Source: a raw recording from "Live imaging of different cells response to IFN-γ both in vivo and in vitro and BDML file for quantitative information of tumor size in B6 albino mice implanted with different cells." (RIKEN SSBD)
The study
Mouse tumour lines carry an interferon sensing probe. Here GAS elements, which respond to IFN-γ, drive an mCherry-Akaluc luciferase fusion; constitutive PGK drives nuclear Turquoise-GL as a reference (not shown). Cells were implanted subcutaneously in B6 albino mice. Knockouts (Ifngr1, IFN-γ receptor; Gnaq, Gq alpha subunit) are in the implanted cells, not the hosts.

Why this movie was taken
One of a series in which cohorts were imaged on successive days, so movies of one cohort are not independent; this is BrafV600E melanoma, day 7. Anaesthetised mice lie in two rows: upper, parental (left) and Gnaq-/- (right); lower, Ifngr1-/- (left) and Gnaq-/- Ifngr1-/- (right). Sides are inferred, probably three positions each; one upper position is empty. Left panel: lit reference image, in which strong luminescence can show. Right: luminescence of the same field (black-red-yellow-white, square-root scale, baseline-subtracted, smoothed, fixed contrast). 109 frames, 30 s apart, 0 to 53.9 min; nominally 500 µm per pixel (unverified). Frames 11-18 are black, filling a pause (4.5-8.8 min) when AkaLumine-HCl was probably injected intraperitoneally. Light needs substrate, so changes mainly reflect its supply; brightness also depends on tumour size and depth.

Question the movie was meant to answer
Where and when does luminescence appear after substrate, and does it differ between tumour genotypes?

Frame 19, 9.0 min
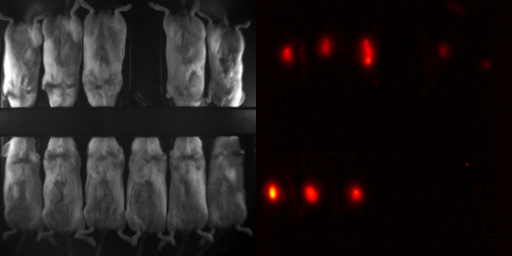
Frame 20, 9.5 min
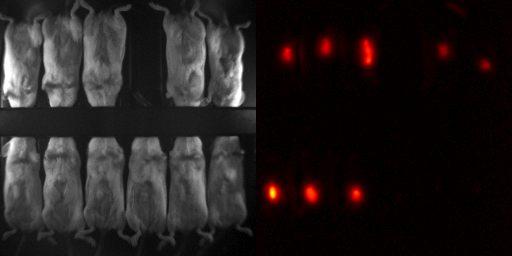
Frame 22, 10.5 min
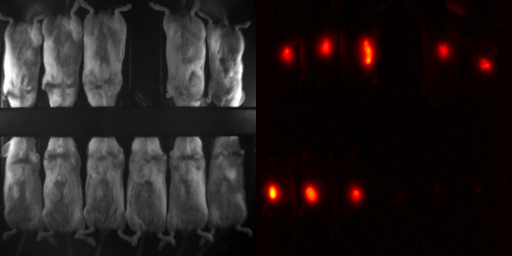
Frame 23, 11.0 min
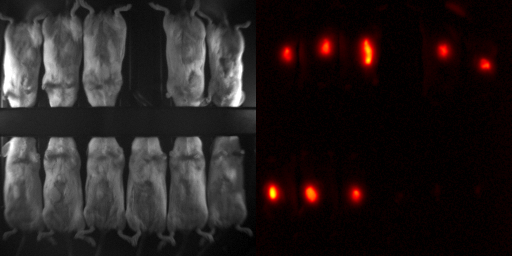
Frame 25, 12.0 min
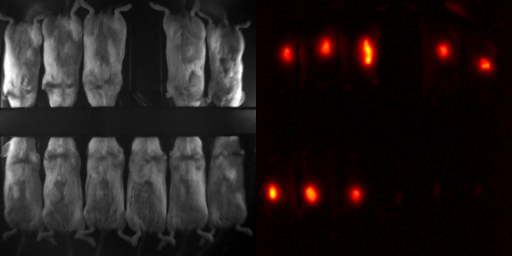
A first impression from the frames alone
Combined loss nearly abolishes light although either single loss leaves bright tumours. Frames: the two presumed Gnaq-/- and three presumed Ifngr1-/- tumours emit strongly. All three double knockouts stay near the detection limit, at their own maxima about a hundredfold below the Ifngr1-/- average (notes). Established: the double knockout and the Ifngr1 single knockout should be equally blind to IFN-γ, so unequal IFN-γ sensing cannot explain their gap. Inference: Gq signalling may sustain receptor-independent reporter output or engraftment, and this may only become limiting when IFNGR1 is absent. A low-baseline clone or poor tumour take is equally compatible. Sides are inferred, and the same cohort was seen on other days, so this is not independent replication.

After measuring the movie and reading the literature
Double-knockout melanomas glow far less than single knockouts
In one group of mice, three of three melanomas presumed to lack both the interferon-gamma receptor and the Gq protein gave about a hundredfold less reporter light than tumours lacking only one, but the original authors already reported double-knockout dimness, and the gap is much smaller in a second group.

First, what could not be tested: cell number, tumour volume, Turquoise-GL, each clone's basal output and an independent double-knockout clone are not in this movie. Everything about cause is inference or comes from the paper.

What is seen is real. On day 7 of the July cohort, three of three presumed double knockouts peaked at 0.0065, 0.0019 and 0.0015, below three of three Ifngr1-/- (0.22-0.50) and two of two Gnaq-/- tumours (0.63-0.97). The geometric peak ratio to Ifngr1-/- is 135, staying at 86-268 when mice are left out and at 95 or more under plausible clipped offsets. Display, smoothing or clipping could shift its size, not create it. The faint spots rise and fade after substrate, though they peak later than Ifngr1-/- spots.

The direction repeats and the size does not. The double-knockout group is lowest in four of four other four-genotype movies, but these add one independent cohort only. Peak ratios are 18 on July day 3, and 3.4, 5.4 and 8.0 on May days 3, 5 and 7. On May day 7 one Ifngr1-/- tumour overlaps the double knockouts (8 of 9 pairs). The hundredfold gap is thus a one-movie figure. The gap grows clearly between July days 3 and 7; in May the growth is not secure. 'Either single loss leaves bright tumours' also fails to generalise: on May day 7, parental light exceeds Ifngr1-/- about 12-fold and Gnaq-/- about 3-fold (integrated geometric means). Against the product of the single losses, July shows a large shortfall, about 200-fold on day 7, while May shows 1.7- to 3.3-fold, and its day 5 and day 7 ranges include no interaction. Synergy is not established.

The first reader was right that two receptor-null lines should be equally blind to IFN-gamma (established knowledge), so something else differs. A Gq route to reporter output is untested. A mixture of fewer cells, weaker transgene expression and lower GAS drive is more likely (60%), and a clone difference remains a serious contributor (40%, overlapping).

The nearest paper I opened, and the inferred source, is PMC10511040. It says Gnaq-/- tumours were markedly brighter than double knockouts, and its Fig. 4A caption covers all four genotypes. It asks why Ifngr1-/- cells had higher GAS activity than double knockouts by flow cytometry, and supposes other cytokines activate JAK-STAT. It reports reduced Turquoise-GL with a still-low mCherry ratio in double knockouts, and warns about tumour volume. The proposed Turquoise-GL normalisation was therefore already done; the culture baselines, independent clones and Gnaq re-expression were not found in the text read. Only the unstated ratio, its growth in July and its cohort dependence remain, and they describe data already plotted. Interest is low.

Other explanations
Probabilities overlap, since causes can act together.
(a) Low-output or poorly growing DKO clone, substantial contributor: about 40%. FOR: knockout lines came from single-cell dilution cloning; DKO is lowest from day 3 in both cohorts; a fixed-ratio clone is compatible with May. AGAINST as sole cause: Turquoise-GL was normalised by sorting before injection, and the July gap grows.
(b) Biological epistasis (Gq sustains receptor-independent output or survival): about 12%. FOR: July DKO light is below the product of the single losses: integrated index 0.0045 on day 7, 0.055 on day 3 (1 = no interaction). AGAINST: May indices are only 0.30, 0.60, 0.32, and the leave-one-out peak ranges on days 5 and 7 include 1 (0.28-1.10; 0.05-1.59). No mechanism was tested.
(c) Substrate, depth or position as main cause: under 5%. FOR: DKO peaks later in July. AGAINST: DKO signals rise and clear, and both cohorts agree in direction.
(d) Different genotype layout: about 5%. FOR: sides inferred. AGAINST: the dim triplet recurs on the same side and matches the paper's Gnaq-/- greater than DKO result.
(e) Display, smoothing, baseline clipping or excerpting: under 2% for the existence of the gap; they could change its size roughly 1.4-fold.

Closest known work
Nearest: PMC10511040 (opened; inferred source). Same lines and imaging, DKO dimness, the Ifngr1-versus-DKO reporter gap per cell, and an explanation. Left unstated in the text read: the bioluminescence ratio itself, its growth in July and its cohort dependence. That is a description of data already plotted, not a new finding.
PMC4597191 (passages opened): COX-2 loss in Braf V600E melanoma raises IFN-gamma, IL-12, CXCL10 and type I IFN-stimulated genes. It supports a cytokine-rich environment after PGE2 loss, but involves Ptgs knockouts, not Gnaq/Ifngr1 or this reporter.
PMC11171215 (not opened; search opening only): GAS-luciferase tumour reporters for checkpoint screening; no Gnaq/Ifngr1 comparison seen.
Konishi et al. 2021 (Gnaq loss in these melanomas), cited by the source paper; not found by search and not read.

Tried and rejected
Rejected for the existence of the gap: display scale (inverted); clipped offset, level rounding and timing; spill-over (separate spots); missed injection (signals rise and fall); saturation (2e-5 of pixels).
Withdrawn after the check: that the gap widens securely in both cohorts. It does in July; in May leave-one-out ranges overlap.
Not separable: cell number, transgene silencing, GAS activity per cell, clone baseline.
Searches for Gnaq or IFNGR1 loss in tumour survival found no closer paper.

